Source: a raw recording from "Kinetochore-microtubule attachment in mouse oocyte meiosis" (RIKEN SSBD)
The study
The authors ask how the stability of kinetochore-microtubule attachments is regulated in space and time during meiosis I in mouse oocytes, looking at Aurora B/C kinase, the phosphatase PP2A-B56, BubR1, Cdk1 and bivalent stretching.

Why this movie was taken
It is one of many recordings of oocytes expressing different fusions, collected to compare them; it was not chosen for what it shows. The caption lists mNeonGreen-Nsl1, PP2A-B56ε-mNeonGreen or PP2A-B56ε-mNeonGreen-Nsl1; the file name lists only the first and third. Which one this oocyte had is not recorded. Nsl1 is a kinetochore protein, so the third fusion was presumably meant to place PP2A-B56ε at kinetochores. Left panel: confocal fluorescence, maximum projection of 17 planes 1.5 µm apart, so depth is lost; green is the fusion, magenta is H2B-mCherry (chromosomes). Right panel: transmitted light, middle plane only. Field 30 µm, 0.068 µm per pixel. 90 frames, about 10 min apart, 0 to 891.7 min; the stage at the first frame is not recorded. One frame is missing and black. Whole-field jumps are probably the microscope re-centring. Contrast is fixed per channel for this movie, so a weak channel may show mostly background; bleaching is uncorrected.

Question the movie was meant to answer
With this fusion expressed, where is the green signal over time, and how do the chromosomes behave during meiosis?

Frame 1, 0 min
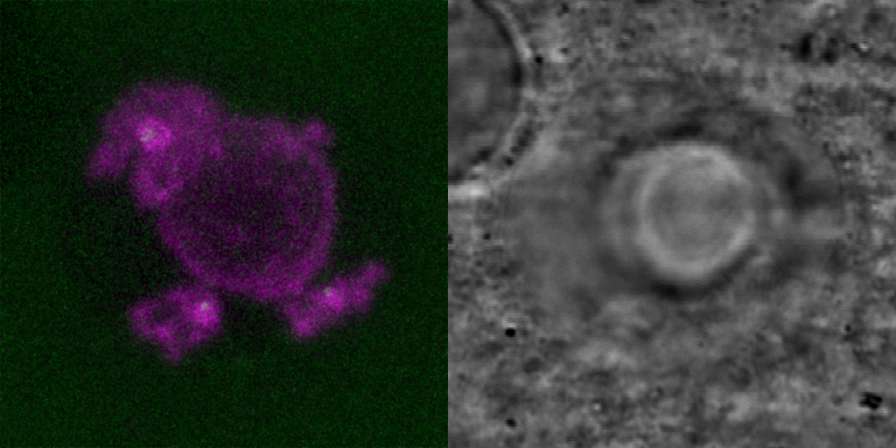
This is a mouse oocyte at, or just before, the start of meiosis I. Its 20 bivalents, paired homologues held together by crossovers and cohesin, normally condense as the nuclear envelope (germinal vesicle) breaks down. A spindle then assembles without centrioles, and kinetochores capture microtubules, often wrongly at first. Aurora B/C destabilises attachments, while PP2A-B56, recruited by BubR1, opposes it. As bivalents stretch and Cdk1 activity rises, attachments stabilise, and anaphase I then separates the homologues and expels a polar body. If this oocyte carries the Nsl1-fused phosphatase, the test is whether PP2A placed at kinetochores alters that timing; if it carries Nsl1 alone, it serves as a kinetochore marker.

The oocyte still looks prophase-arrested. H2B-mCherry shows uncondensed chromatin wrapped as a shell around the large nucleolus, the round body in transmitted light, with further clumps nearby and no separate bivalents. This surrounded-nucleolus arrangement is typical of fully grown, competent oocytes. Smooth nucleoplasm around the nucleolus, against granular cytoplasm, suggests an intact envelope, as does slightly weaker fusion signal there. The fusion is faint but concentrates in a few spots within the brightest H2B clumps, probably chromocentres, where mouse centromeres cluster, so it may already mark centromeres.

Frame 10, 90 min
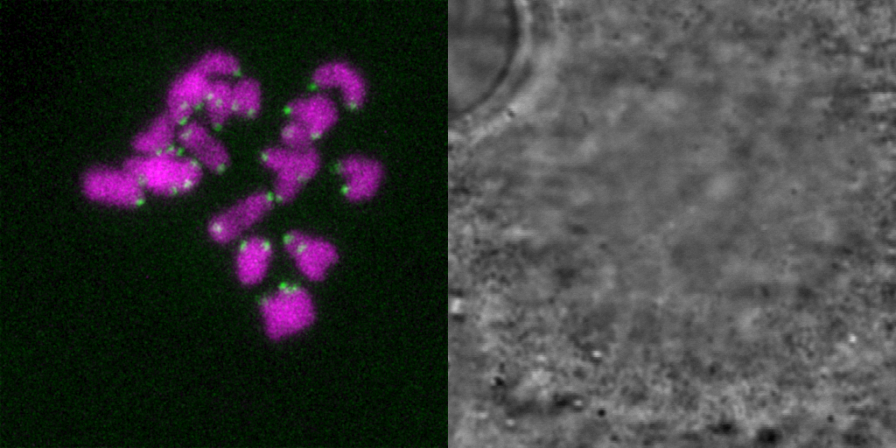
The oocyte has resumed meiosis and entered prometaphase I. By 20 min the nucleolus had dissolved and its chromatin shell was collapsing, while a round zone of extra fusion signal filled the old nuclear area and coated the chromatin. That signal was gone by 30 min, probably because the fusion entered the nucleus as the envelope became leaky, then dispersed when it broke down. Rising Cdk1 activity normally drives these steps.

From 30 to 90 min the chromatin condensed into a compact mass, then resolved into separate bivalents, some still overlapping. The fusion sharpened from a few clusters into many dots, often paired, at bivalent tips and edges, so it now marks kinetochores as outer assembly proceeds; either Nsl1 fusion would do this. Bivalents are spreading apart, with many kinetochores facing the space between them. In other mouse oocytes, growing microtubules push chromosomes outward like this, so an unseen microtubule ball probably lies there. There is no sign of biorientation yet.

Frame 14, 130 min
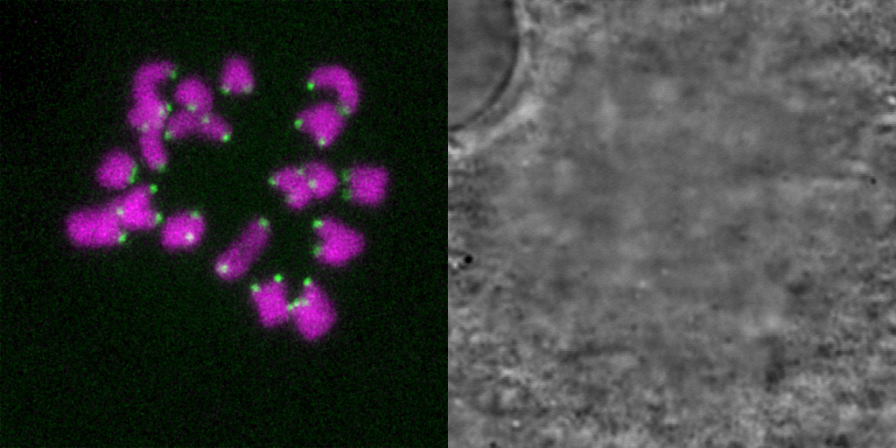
The bivalents are being cleared from the middle of the group and arranged around it, so the oocyte is still in prometaphase I. The crowded cluster on one side starts coming apart by 110 min, and by 130 min most bivalents lie in an irregular ring around a nearly chromosome-free centre. This gradual movement supports the idea of a growing microtubule ball that pushes arms outward, although the projection cannot distinguish a ring from a shell. In other mouse oocytes, chromosomes form such a belt on the spindle surface before the spindle elongates and stretches them [PMC12457643], mostly with lateral, unstable attachments.

Many bivalents hold both homologues' kinetochores, marked by the fusion, on their inner side with arms outward, so they are not being pulled toward opposite poles. One rod-shaped bivalent has kinetochores at opposite ends, but its length barely changes, so this is probably its crossover geometry rather than stretching. The kinetochore dots are still brightening, by roughly a quarter since 90 min, so the fusion is probably still loading as kinetochores mature. That loading brings no sign yet that attachments have stabilised early.

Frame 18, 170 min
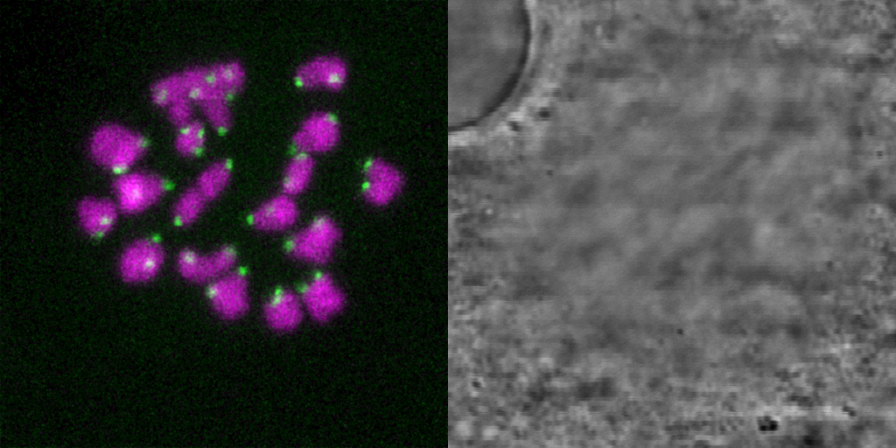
The oocyte is still in prometaphase I, with bivalents shifting relative to one another but not gathering into a plate. The ring around the presumed microtubule ball is loosening: one rod-shaped bivalent moves inward from its edge between 140 and 170 min, and the crowded group beside it partly separates, then regroups. Bivalents probably slide along the ball through lateral contacts and chromosome motors, although in projection some could simply be passing above or below its centre.

That inward-moving rod becomes thinner by 170 min, with its homologous kinetochores farther apart, suggesting brief tension from opposite sides. A change in tilt could look the same, and one time point cannot show stable biorientation. The other rod instead bends into a V, with both kinetochores toward the same side. Such mixed behaviour fits attachments that are still being made and lost. The fusion remains at kinetochores without a clear change in strength.

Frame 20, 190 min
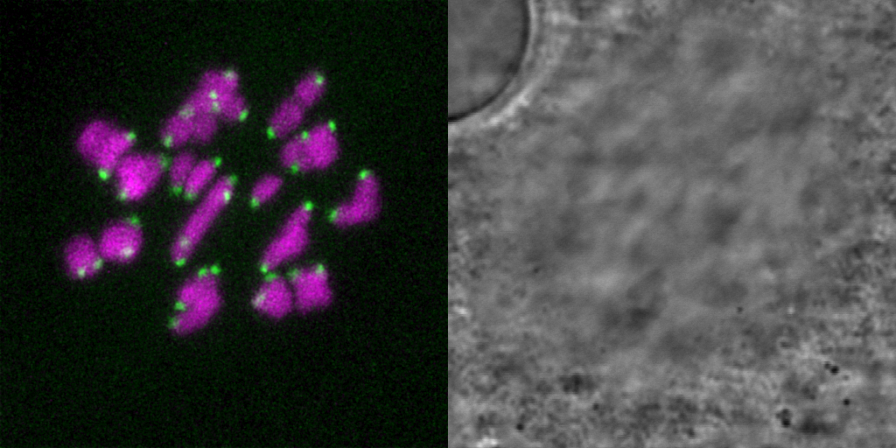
The spindle is probably becoming bipolar, because the bivalents are now lining up along a common axis instead of facing a single centre. By 180 min several have turned nearly parallel, and by 190 min rods in the middle and on one side of the group hold their homologous kinetochores, marked by the fusion, at opposite ends of that axis. A formerly compact bivalent has become a tapered rod, which suggests its homologues are being pulled apart. Shared orientation is hard to explain by random tilt, although lateral binding along parallel microtubule bundles could contribute.

The long central rod is probably two overlapping bivalents: the earlier thin rod and the V, which straightened and met it, now give two kinetochore signals at each end. Its length is therefore not evidence of extreme stretching. Other bivalents still turn both kinetochores to one side, and no plate has formed, so biorientation is partial and its stability untested. The fusion's kinetochore signal shows no clear change.

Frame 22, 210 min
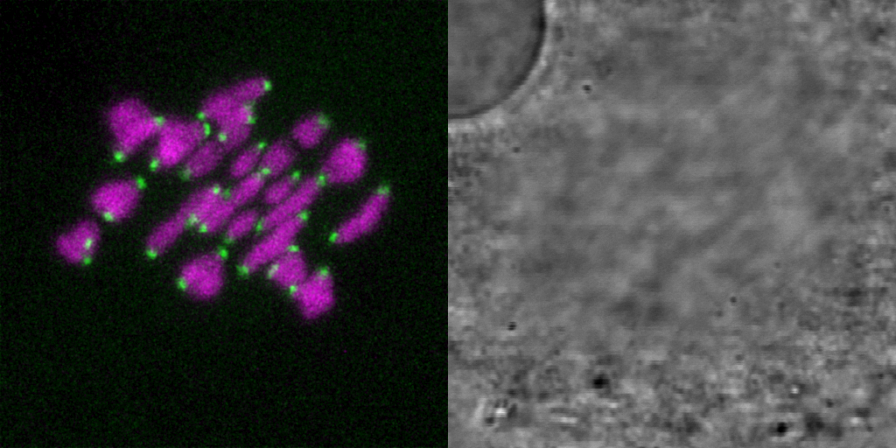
Spindle bipolarity now looks well supported, because the shared axis has persisted through two more time points and recruited more bivalents. The middle, cleared earlier, fills with parallel rods, most with fusion-marked kinetochores at opposite ends. At 200 min the long central rod separates into two side-by-side bivalents, as suspected, and by 210 min they have slid past each other along the axis, so they move independently and are not held at an equator.

The bent bivalent at the edge straightens as its homologous kinetochores move steadily apart, from about 3.5 to 4.8 µm. This suggests pulling from opposite poles, although tilt could contribute. Several plump bivalents have also turned their kinetochores along the axis, while two keep their arms outward, probably resting on the spindle surface.

Bivalents still spread widely along the axis, and the outermost keeps both kinetochores on one side. Biorientation is therefore spreading before congression, still within prometaphase I. Kinetochore fusion signal is not clearly changed.

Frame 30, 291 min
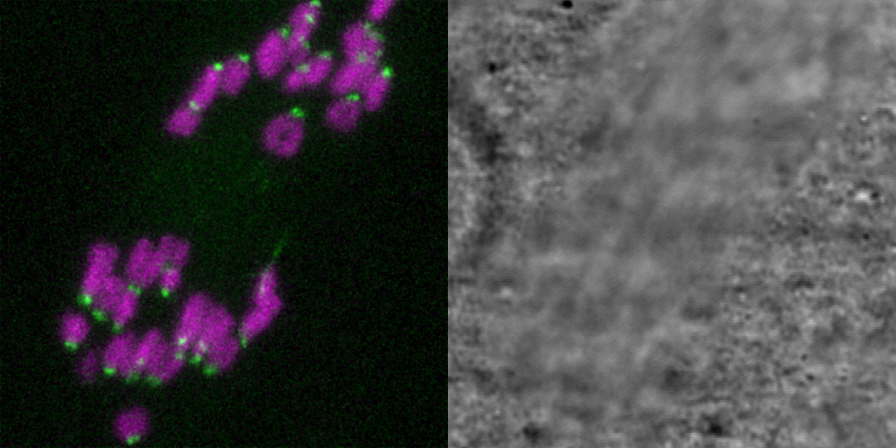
The oocyte has entered anaphase I, and its homologues are moving to opposite poles. Until 260 min, more bivalents turned their fusion-marked kinetochores to opposite ends of the spindle axis and drew closer together, but no tight plate formed. At 281 min a few small chromosomes, each with kinetochores facing its nearer pole, lay at both ends of the group, so some homologues had probably already parted. By 291 min two masses lie roughly 20 µm apart, with kinetochores leading and arms trailing. Such a fast split fits separase cutting arm cohesin.

Anaphase comes about 4.4 h after envelope breakdown. That is early, since other work still finds metaphase I at 6 h [PMC7253481], but three other oocytes of this set divide at about 4.7 to 5.8 h, so much of the earliness may come from their shared conditions. Kinetochore-targeted PP2A could stabilise attachments prematurely, but the fusion's identity is unknown.

The kinetochore dots are brightest at 281 min and about a third weaker by 291 min, while faint fusion signal fills the midzone. PP2A-B56 acts at the central spindle in other cells [PMC7108865], which is only a weak hint. One lower chromosome tapers into a fusion-bearing strand, possibly a kinetochore pulled from both poles. The upper mass is cropped, so segregation accuracy cannot be counted.

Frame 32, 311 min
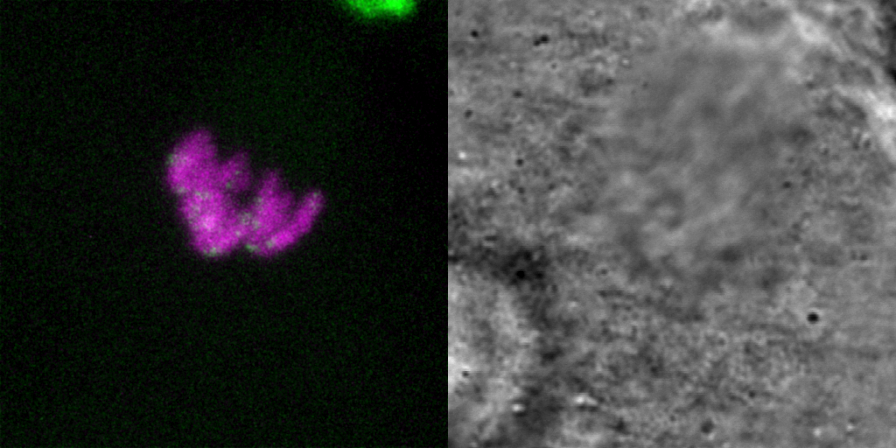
The oocyte is finishing meiosis I: the spindle midzone is being squeezed into a midbody as a polar body probably pinches off. By 301 min the fusion had built up in rows of bright patches about 12 µm wide across the midzone, and by 311 min it is a dense bar roughly 5 µm wide, partly cropped. That narrowing fits an actomyosin ring bundling the antiparallel microtubules. Transmitted light now shows the oocyte margin nearby, but not a complete polar body.

The retained homologues gather into one compact mass, including the outlier near the pole. The tapered chromosome appears to join its edge as a rod; its strand is gone, so any opposing pull has probably been released.

Kinetochore fusion signal falls too fast for bleaching alone, as expected if outer kinetochores partly disassemble when Cdk1 activity drops. The midzone enrichment does not identify the fusion. It appears in three other oocytes of this set too, whose fusions are also unrecorded. It could reflect PP2A-B56, or perhaps kinetochore material carried there: in mouse oocytes Prc1 binds kinetochores through the Ndc80 complex and gathers at the midzone in anaphase I [PMC7253481].

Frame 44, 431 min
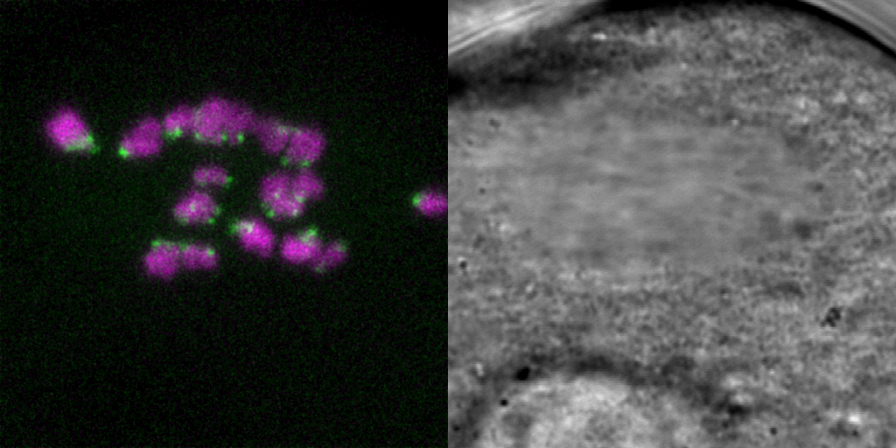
The oocyte has gone directly into meiosis II and is building a new spindle, probably without forming a nucleus. Until 351 min the retained chromosomes packed into one tight mass with little kinetochore fusion signal, as expected while Cdk1 activity is low. The fusion bar, probably the midbody, was still beside them at 351 and 391 min whenever it lay in the field.

From 371 min fusion dots sharpen again as the mass loosens, and by 391 min the chromosomes are widely spread. Bleaching cannot raise the signal, so outer kinetochores are probably reassembling as Cdk1 activity recovers.

By 411 to 431 min a granule-free zone about 23 µm long lies parallel to the cortex, probably the spindle. Most peripheral chromosomes hold their kinetochores inward with arms outward, repeating the early prometaphase I pattern. Others scatter along the axis and one lies far out near an end, so there is no plate. Small bodies could be small chromosomes or separated sisters; the projection cannot tell.

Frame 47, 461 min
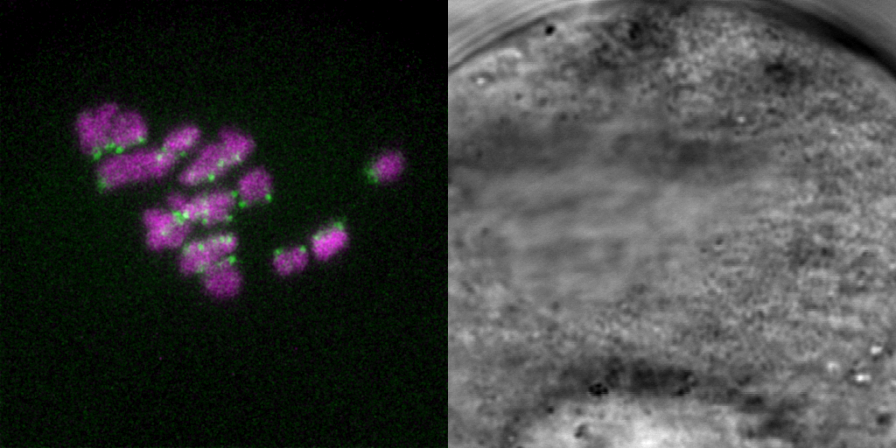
The oocyte is in prometaphase II, and its chromosomes are starting to congress toward the middle of the new spindle, though unevenly. Two that lay toward one spindle end at 431 min have joined the main group by 451 min. By 461 min that group forms a thick, slanted band across the fibrous, granule-free spindle zone.

Some sister kinetochores, marked by the fusion, now appear as two dots about 1.6 to 1.8 µm apart along the spindle axis, suggesting attachment to opposite poles. One small body between the band and the far outlier shows such a pair, so it is probably a sister pair and not a separated sister. An X-shaped chromosome has splayed arms, as expected once arm cohesin is gone and sisters are joined mainly near their centromeres.

Peripheral chromosomes still point arms outward, and the far outlier stays about 14 µm from the group with its kinetochores facing it, so it has not congressed. Kinetochore dots are little changed, but weaker fusion signal now also rises along the chromosome arms, which were almost free of it earlier in meiosis.

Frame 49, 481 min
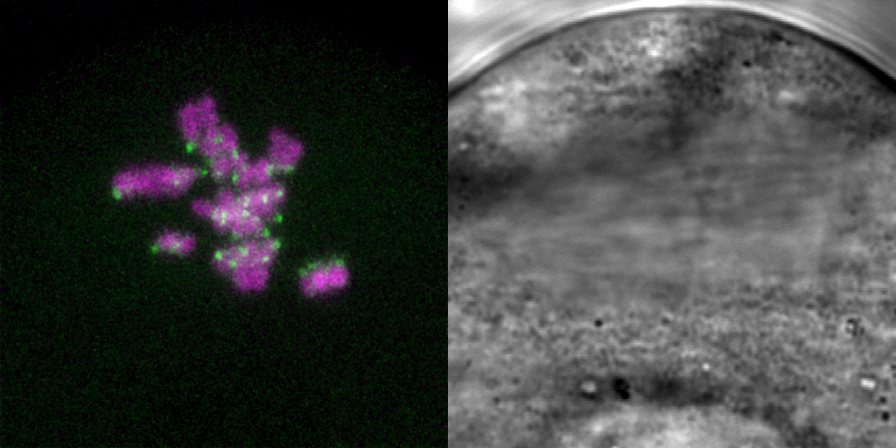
The oocyte is aligning its meiosis II chromosomes from both sides of the spindle, but still has no complete plate. The outlying end of the slanted band slides about 4 µm along the spindle axis relative to the other end, leaving the band narrower and more nearly perpendicular to the spindle fibres. The far chromosome disappears from its site by 471 min, when a similar body lies beside the band with kinetochores facing inward. It has probably congressed kinetochore-first, although the projection does not track it continuously.

A brighter chromosome lags behind at about 5 µm. By 481 min it looks larger and carries more kinetochore dots, so the small sister pair that touched it at 471 min has probably slid over it. A different small chromosome appears on the opposite side; the band already bulged there at 471 min, so it has probably left the band rather than crossed the equator.

One 5 to 6 µm rod keeps fusion dots near opposite ends throughout. It could be two overlapping chromosomes or homologues that failed to separate at anaphase I. Kinetochore dots hold steady while fusion signal along the arms keeps rising.

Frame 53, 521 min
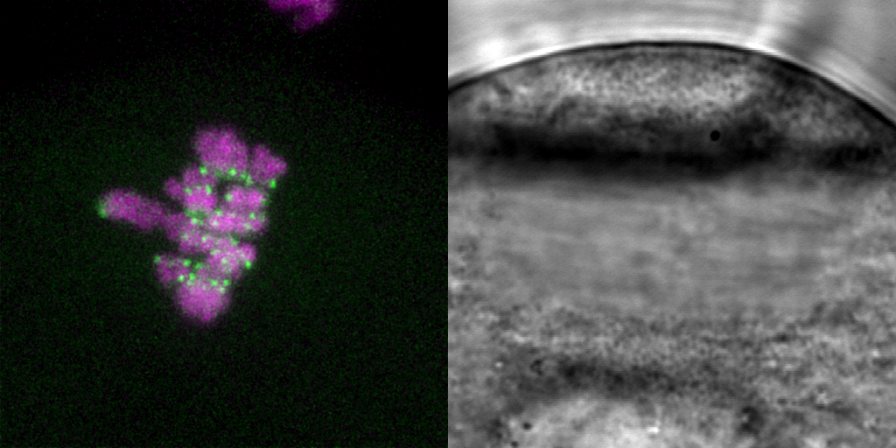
The oocyte has congressed almost all its meiosis II chromosomes and is close to metaphase II. The lagging bright chromosome reaches the end of the band by 491 min and merges with it by 501 min, and the small sister pair is also no longer separate. By 511 min the group is an ordered plate, perpendicular to the spindle fibres, with many fusion-marked kinetochores in rows facing both poles, so most sisters are probably bioriented. Larger chromosomes at the plate's edges hold kinetochores inward and arms outward. There is no anaphase. Kinetochore dots stay bright, and the fusion also coats the chromosome arms more strongly than at 481 min.

The rod remains the exception: its outer end, with a fusion dot, points poleward while its inner end reaches the plate. It could be mono-oriented, with its arms trailing, or an unseparated homologue pair whose inner kinetochores are hidden among others.

Chromatin just outside the oocyte margin enters the field by 511 min, probably the first polar body's. It shows no kinetochore dots and almost no fusion along it, so the coating belongs to the oocyte's own chromosomes, and it supports the extrusion only inferred earlier.

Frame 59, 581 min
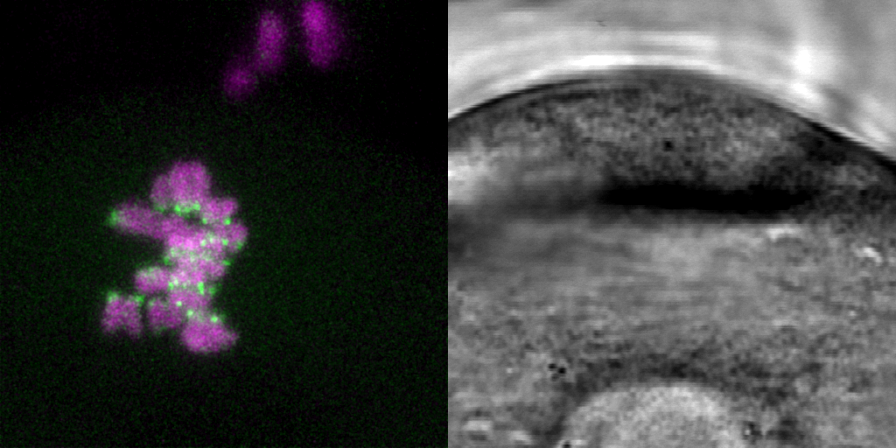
The oocyte remains in meiosis II without anaphase, but it is not holding the orderly plate it had built, so this is an imperfect metaphase. Normal mouse eggs arrest here because Emi2 inhibits the APC/C; the continued association of the chromosomes fits that, though an unsatisfied checkpoint could also contribute.

The protruding rod draws into the plate by 531 min, re-emerges from 541 min, shortens, then extends again, apparently toward the same pole with a fusion dot at its tip. It probably has a bias toward that pole, but the projection cannot rule out different chromosomes.

From 561 min an X-shaped chromosome leaves the plate's deeper end, reaching about 5 µm from it by 581 min. Its two fusion dots, about 2 µm apart along the spindle axis, face the spindle while its arms splay outward, so its sisters may be under tension even off-centre. The cortical end of the plate also shifts before the group becomes ragged. Unstable attachments or unbalanced forces could cause this.

Several separate chromatin bodies, probably in the polar body, now show no kinetochore dots and almost no fusion along them. The oocyte's chromosomes keep both, with kinetochore dots still standing out from an arm coating little stronger than at 521 min.

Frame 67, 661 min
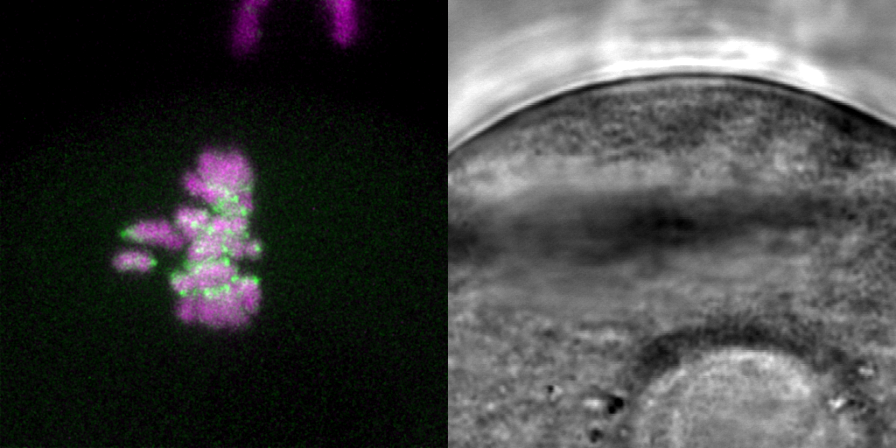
The oocyte stays in meiosis II without anaphase, repeatedly losing and rebuilding its plate, so chromosome alignment here is dynamic and incomplete. The X-shaped chromosome moves back toward the group and can no longer be told apart from it by 621 min. At 611 min the cortical end lies a few micrometres toward the opposite spindle end, its kinetochores facing inward; by 621 min it has realigned. Bioriented sisters can oscillate, but the whole end shifting suggests unbalanced forces on neighbouring chromosomes, although spindle rotation could exaggerate it in projection.

From 631 min a small chromosome lies outside the plate, reaching nearly 6 µm from its middle by 651 min. At 661 min its clearest fusion dot faces the plate, so it may be gliding back kinetochore-first, or be a separated sister. The rod still returns toward the same pole, tip dot outward, supporting a persistent bias.

The fusion coats the arms about half again more strongly than at 581 min, far more than H2B-mCherry rises, while polar-body chromatin stays nearly free of it. It could be PP2A-B56 held on chromosomes by RepoMan, as in mitotic cells [PMC4703885], or surplus fusion binding chromatin. If PP2A is targeted here, it has not locked every chromosome in place.

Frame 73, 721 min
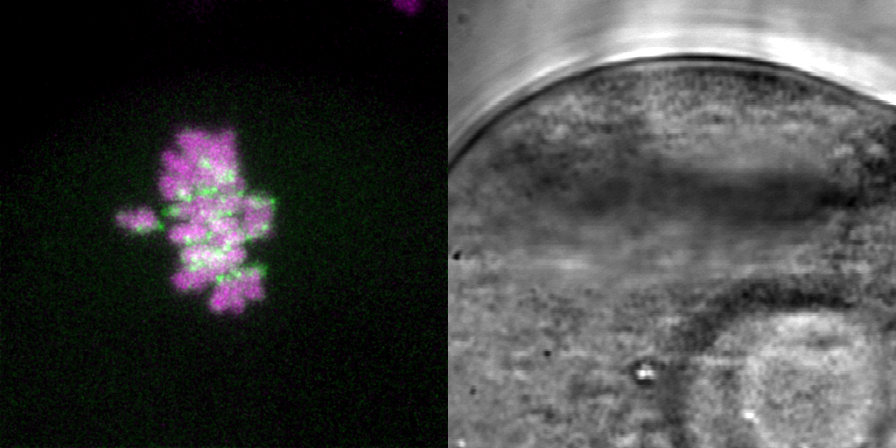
The oocyte still holds its meiosis II arrest without a stable plate, and its attachments keep being rebalanced. At 711 min many chromosomes lie in parallel rows with fusion-marked kinetochores toward both spindle ends, so most are probably bioriented, yet others stray to either side.

The small outlying chromosome does not glide back: it stays about 5 to 6.5 µm from the plate's middle for the whole hour, moving slightly outward, then inward. Its clearest fusion dot mostly faces the plate. Simple pulling toward the nearer pole would normally put the kinetochore outward, so a lateral attachment, or a link to the opposite pole balanced by outward push on the arms, is more likely. Whether it is a sister pair or a single sister remains open.

The neighbouring rod extends by 671 to 681 min with its tip dot outward, retracts by 701 min and briefly reappears at 711 min, consistent with its poleward bias. A deep-end chromosome shifts toward the opposite side, kinetochores facing inward. The fusion's arm coating levels off, and kinetochore dots still stand out above it.

